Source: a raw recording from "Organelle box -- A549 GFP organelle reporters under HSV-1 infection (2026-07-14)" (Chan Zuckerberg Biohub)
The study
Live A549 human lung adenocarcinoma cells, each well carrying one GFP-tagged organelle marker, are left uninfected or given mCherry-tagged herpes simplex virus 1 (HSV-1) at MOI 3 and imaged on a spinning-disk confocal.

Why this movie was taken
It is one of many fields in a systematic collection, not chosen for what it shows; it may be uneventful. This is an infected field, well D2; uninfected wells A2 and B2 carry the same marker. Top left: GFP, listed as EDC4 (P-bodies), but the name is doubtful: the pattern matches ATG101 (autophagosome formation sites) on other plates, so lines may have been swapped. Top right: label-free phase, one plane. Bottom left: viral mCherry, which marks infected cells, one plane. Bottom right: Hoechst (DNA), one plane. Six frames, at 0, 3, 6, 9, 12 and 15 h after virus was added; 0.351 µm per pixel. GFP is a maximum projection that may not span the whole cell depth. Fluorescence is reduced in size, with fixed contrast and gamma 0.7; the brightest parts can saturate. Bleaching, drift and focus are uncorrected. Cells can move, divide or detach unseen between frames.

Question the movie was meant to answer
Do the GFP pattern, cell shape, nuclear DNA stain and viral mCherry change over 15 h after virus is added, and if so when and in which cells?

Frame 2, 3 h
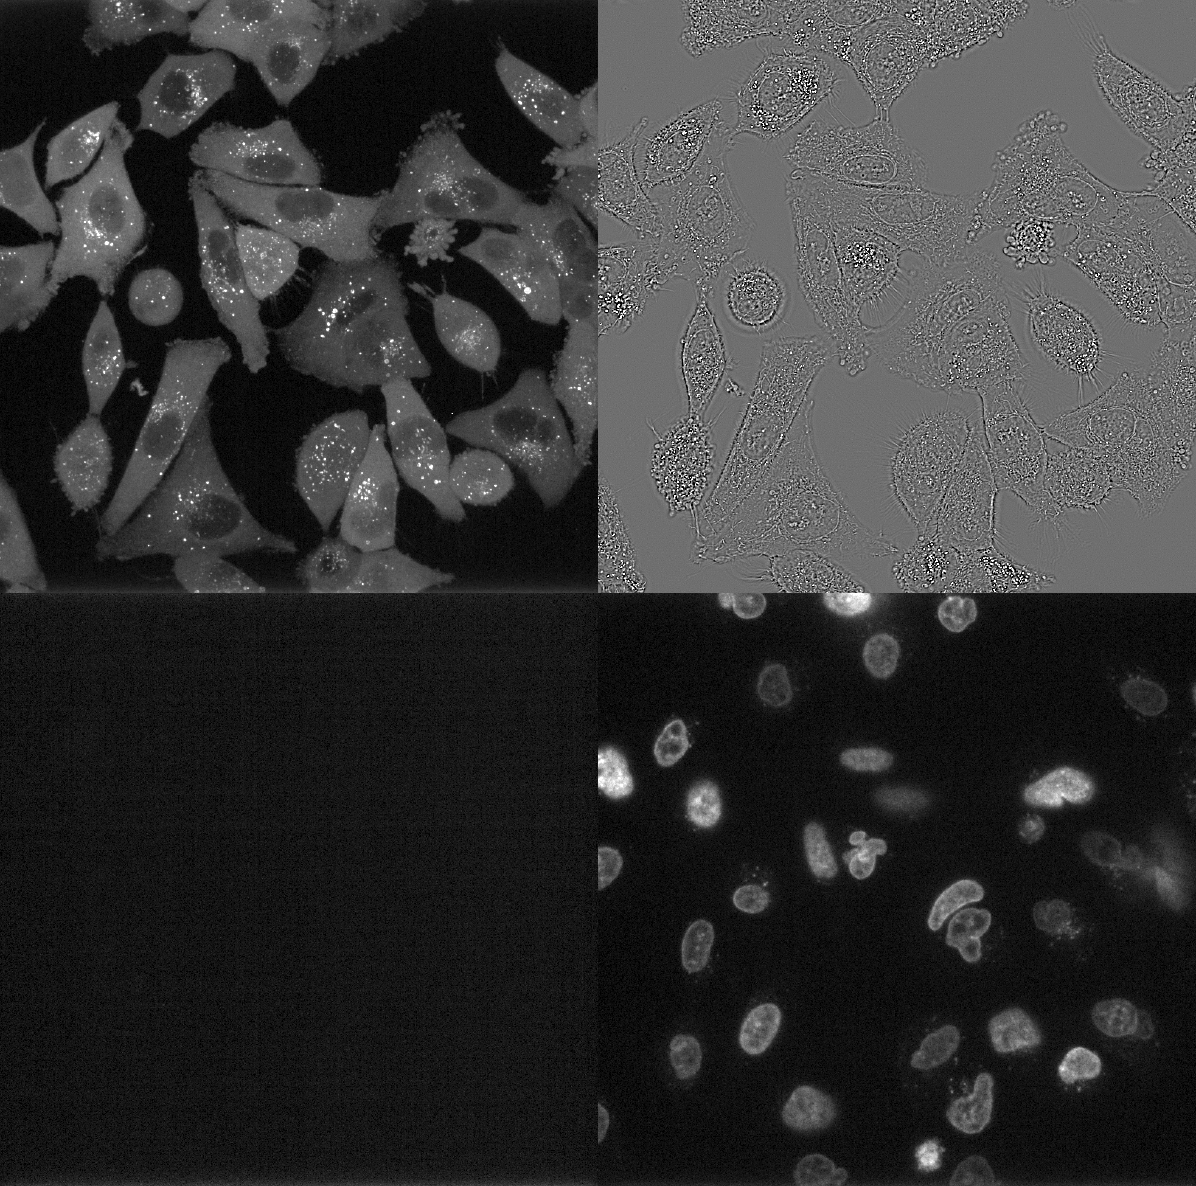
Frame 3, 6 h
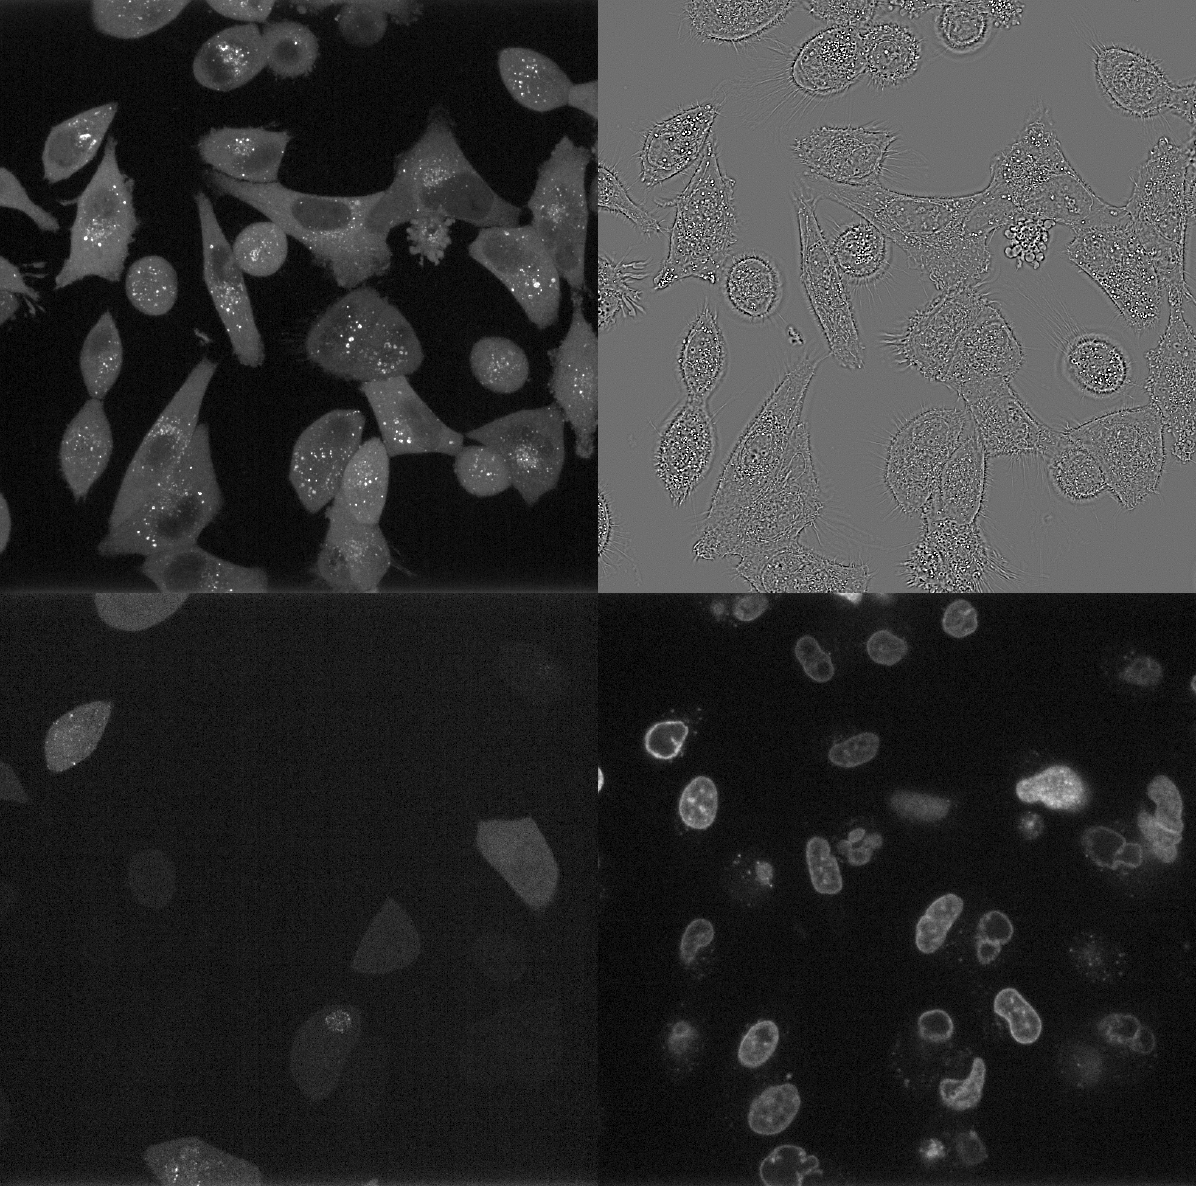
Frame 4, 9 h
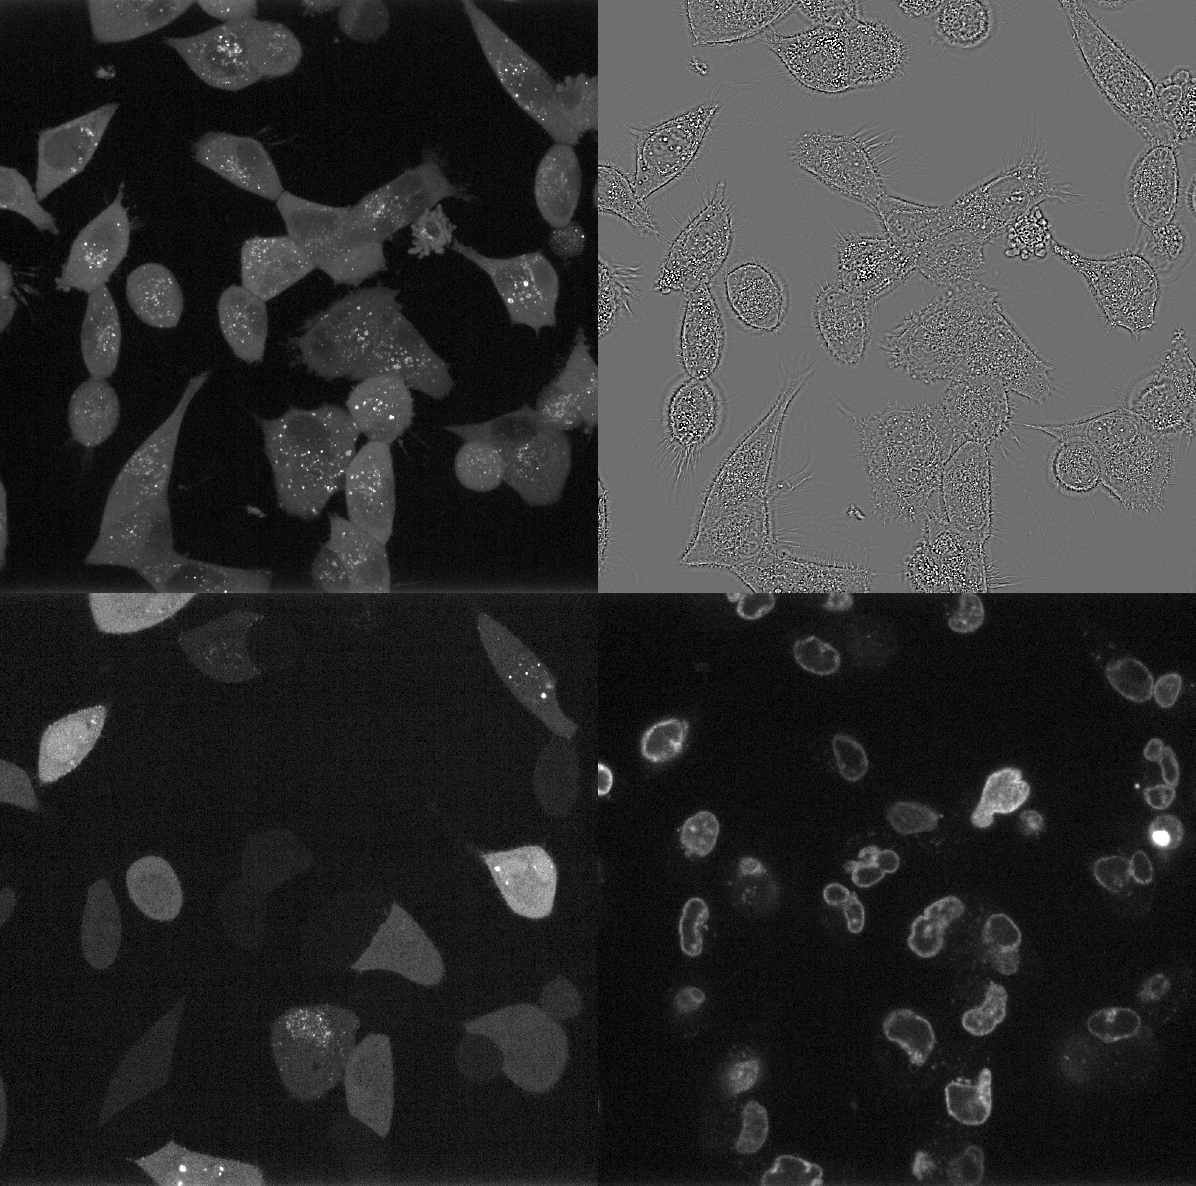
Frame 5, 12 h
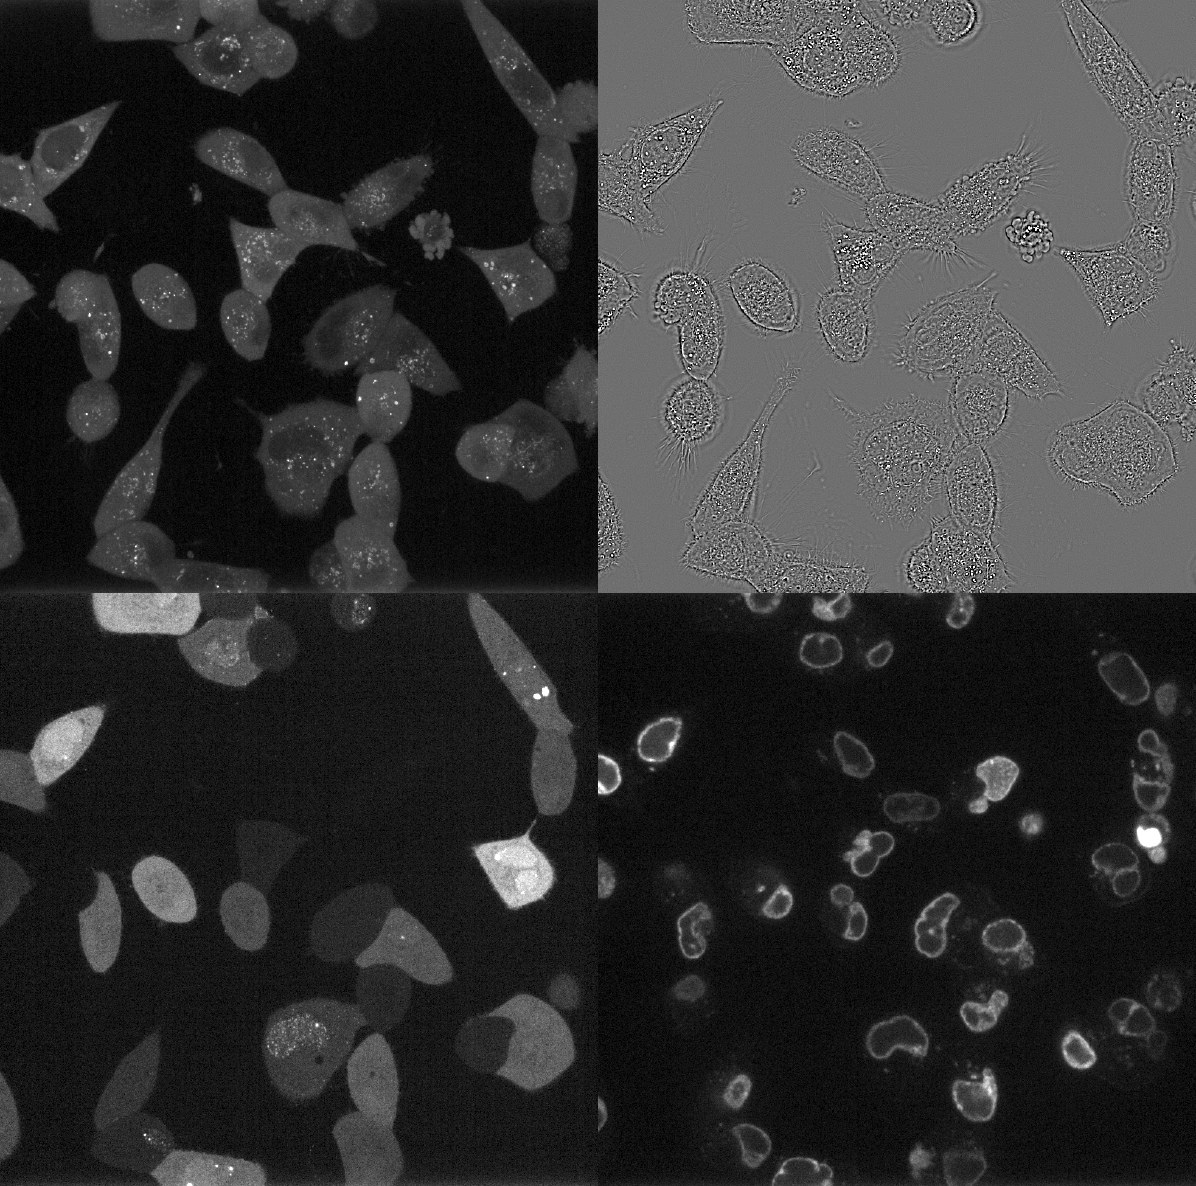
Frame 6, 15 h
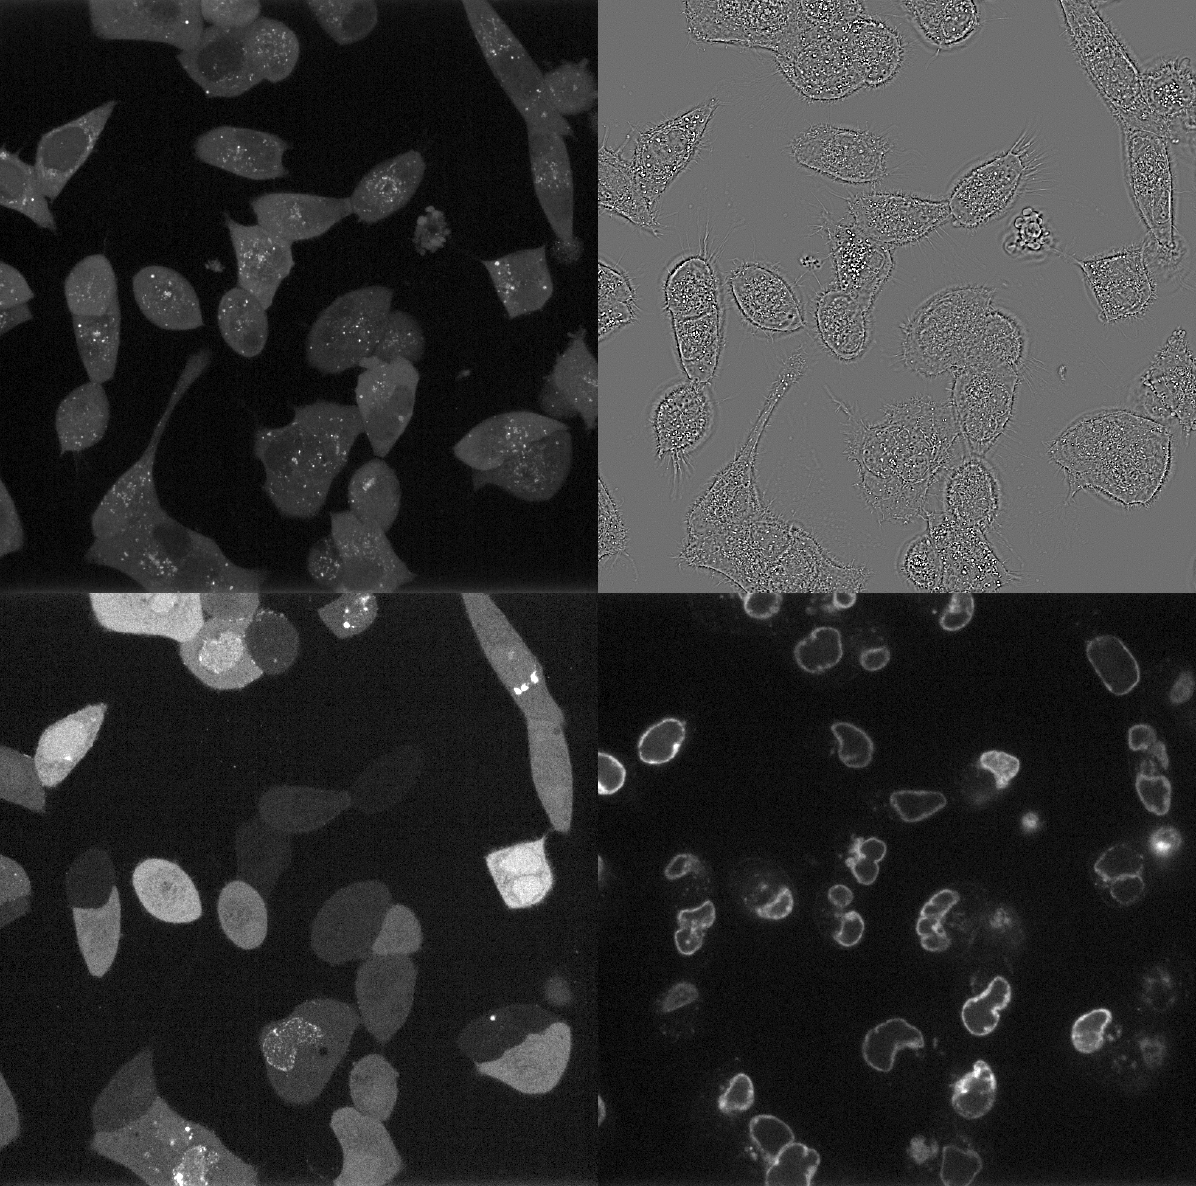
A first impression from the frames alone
Two unequally infected A549 cells appear to fuse and pool cytoplasm, while other touching pairs stay separate. Seen: at 12 h a sharp border separates a bright cell from a neighbour with about sevenfold less cytoplasmic mCherry. At 15 h both share nearly one level, with donor loss and recipient gain; the border is gone in mCherry, GFP and phase, and two nuclei lie close together. Known: gB, gD and gH/gL drive fusion, but many non-syncytial HSV-1 strains fuse infected cells rarely. Inference: local fusion placed a weakly expressing nucleus in a strongly infected cytoplasm. One event between two frames cannot exclude overlap plus coincident expression.

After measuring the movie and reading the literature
Two herpes-infected lung cells probably fused
In one of 27 touching cell pairs compared, a bright herpes-infected lung cell dimmed while its faint neighbour filled up to the same level between 12 and 15 hours, most likely because the two cells fused, which herpes viruses are already known to cause.

The deciding tests for fusion (a membrane label, a z-stack, bleaching one half, frames minutes apart) cannot be made on this file. What follows rests on one event between two frames.

Three infected cells meet at the lower left. A has the long thin process; B is compact with little viral mCherry; C is bright, granule-rich and cut by the image edge. The first reader named the cell with the process as recipient. It is B; A stays separate.

At 12 h B and C are distinct: mCherry 38 and 251, with a sharp step. At 15 h they read 171 and 185 and the step is gone, while the A|B border stays sharp. Many small patches give the same answer. GFP, a different protein, goes from 131 and 98 to 93 and 99, although B's GFP fall alone is within what other cells show. B's nucleus fills with mCherry.

Of 27 touching pairs compared in four infected fields, this is the only one whose brighter cell fell while the dimmer rose to match it; in the other 26 the brighter cell changed by a factor of 0.93 to 1.93. Equal brightness alone would be weak evidence, because 5 of those 26 also ended nearly equal without any donor loss, and one of them later parted.

Overlap is less likely, because projected GFP over B's nucleus fell from 63 to 42 although an overlying C should raise it. Two points count against a full merger: a curved phase line remains at 15 h, mostly along B's nuclear edge but reaching the cell outline, and C's GFP did not rise. A local opening is not separable from complete fusion.

Fusion is the best reading, about 80%. Loss, gain and convergence are seen; membrane fusion is inferred; a viral cause is untested. No repeat appeared in three other infected movies, and none was seen by eye in two uninfected ones.

The projection cannot have produced the mCherry result, which is a single plane, but a single plane leaves overlap open.

The record has no paper and mentions no fusion or strain. The nearest opened paper says HSV-1 fusion is rare without drug or mutation, and that in salubrinal-treated cells infected cells seem to prefer each other. Another shows HSV-1-infected cells sharing host and viral proteins with axons. What remains new is only a live two-protein record of one A549 pair. Any reprogramming of the second nucleus is speculation, since it already looked infected.

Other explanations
1. Late expression catching up in two separate cells, about 8%. Real in this dataset: 5 of the other 26 pairs ended within 1.33-fold of each other without any fall in the bright partner; one of them visibly parted at 18 h (C_2_7), and one kept its GFP border (C_2_9). It does not explain C's 26% fall, the only one of that size among the measured cells.
2. Overlap, with C spreading over or under B and mCherry taken in one plane, about 7%. Against: projected GFP over B's nucleus fell from 63 to 42, although an overlying sheet of C (about 98) should raise it; B's nuclear area itself became mCherry-rich. For: the projection may miss some depth and a phase line remains.
3. Narrow bridge or other partial continuity, about 5%. It would also mix the proteins; this file cannot separate it from a full merger. Gap junctions are too narrow for these proteins (established knowledge).
4. Dimming of C by flattening, focus or leakage: possible for the fall alone, but not with B's simultaneous gain to the same level; counted within 1 and 2.

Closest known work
PMC5962101 (opened, passages), the nearest for the biology: cell fusion is rare in HSV-1 infection; wild-type KOS, F and 17 fuse with salubrinal, more at higher MOI, suggesting that infected cells prefer to fuse with each other; gB, gK, UL20 and UL24 mutants are syncytial. Same: infected-infected fusion within about 12 h. Differs: Vero, drug or mutant driven, fixed or flow readout.
PMC4431828 (opened, passages), the nearest for the readout: VZV-infected cells, and HSV-1-infected MeWo-GFP cells, transfer cellular and viral fluorescent proteins into axons. Same: pooled host and viral proteins. Differs: neurons, mostly VZV.
PMC13556964 (opened, passages): review; syncytia described since 1951, clinical isolates rarely syncytial, mutants easily isolated. Same: the known phenomenon. Differs: no single-pair imaging.
PMC10892784 (opened, passages): gB, gD and gH/gL suffice for fusion. Same: mechanism. Differs: transfection assay.
PMC5671993 (opened, passages): HSV-1 expression onset varies by more than 3 h between cells; supports rival 1.
Left as new: only a live two-protein record of one A549 pair with a measured donor loss.

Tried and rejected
Equal mCherry as a test of fusion: rejected, 5 of 26 other pairs end within 1.33-fold with no donor loss.
Recipient gain alone: rejected, an unfused C_2_7 cell gained 9.1-fold.
Automatic scan for loss and gain regions: it finds the focal event, but also moving cell borders; nine other loss regions were flagged, and those not zoomed were compared only with overview images. It is not an event rate.
Content balance: unusable, donor cut by the edge; in-frame total rose.
Clean loss of the phase border: softened after the closer view.
Pair seeds were placed by hand, some pairs share a cell, and some touch only at 15 h.
Projection, gamma and excerpting: mCherry and Hoechst are single planes, so projection cannot create the mCherry result, but one plane cannot exclude overlap; GFP is a projection. Gamma was undone; cytoplasm of B and C is unsaturated. The 3 h spacing hides the event itself.
Eight literature searches found no live two-cell HSV-1 fusion in A549.

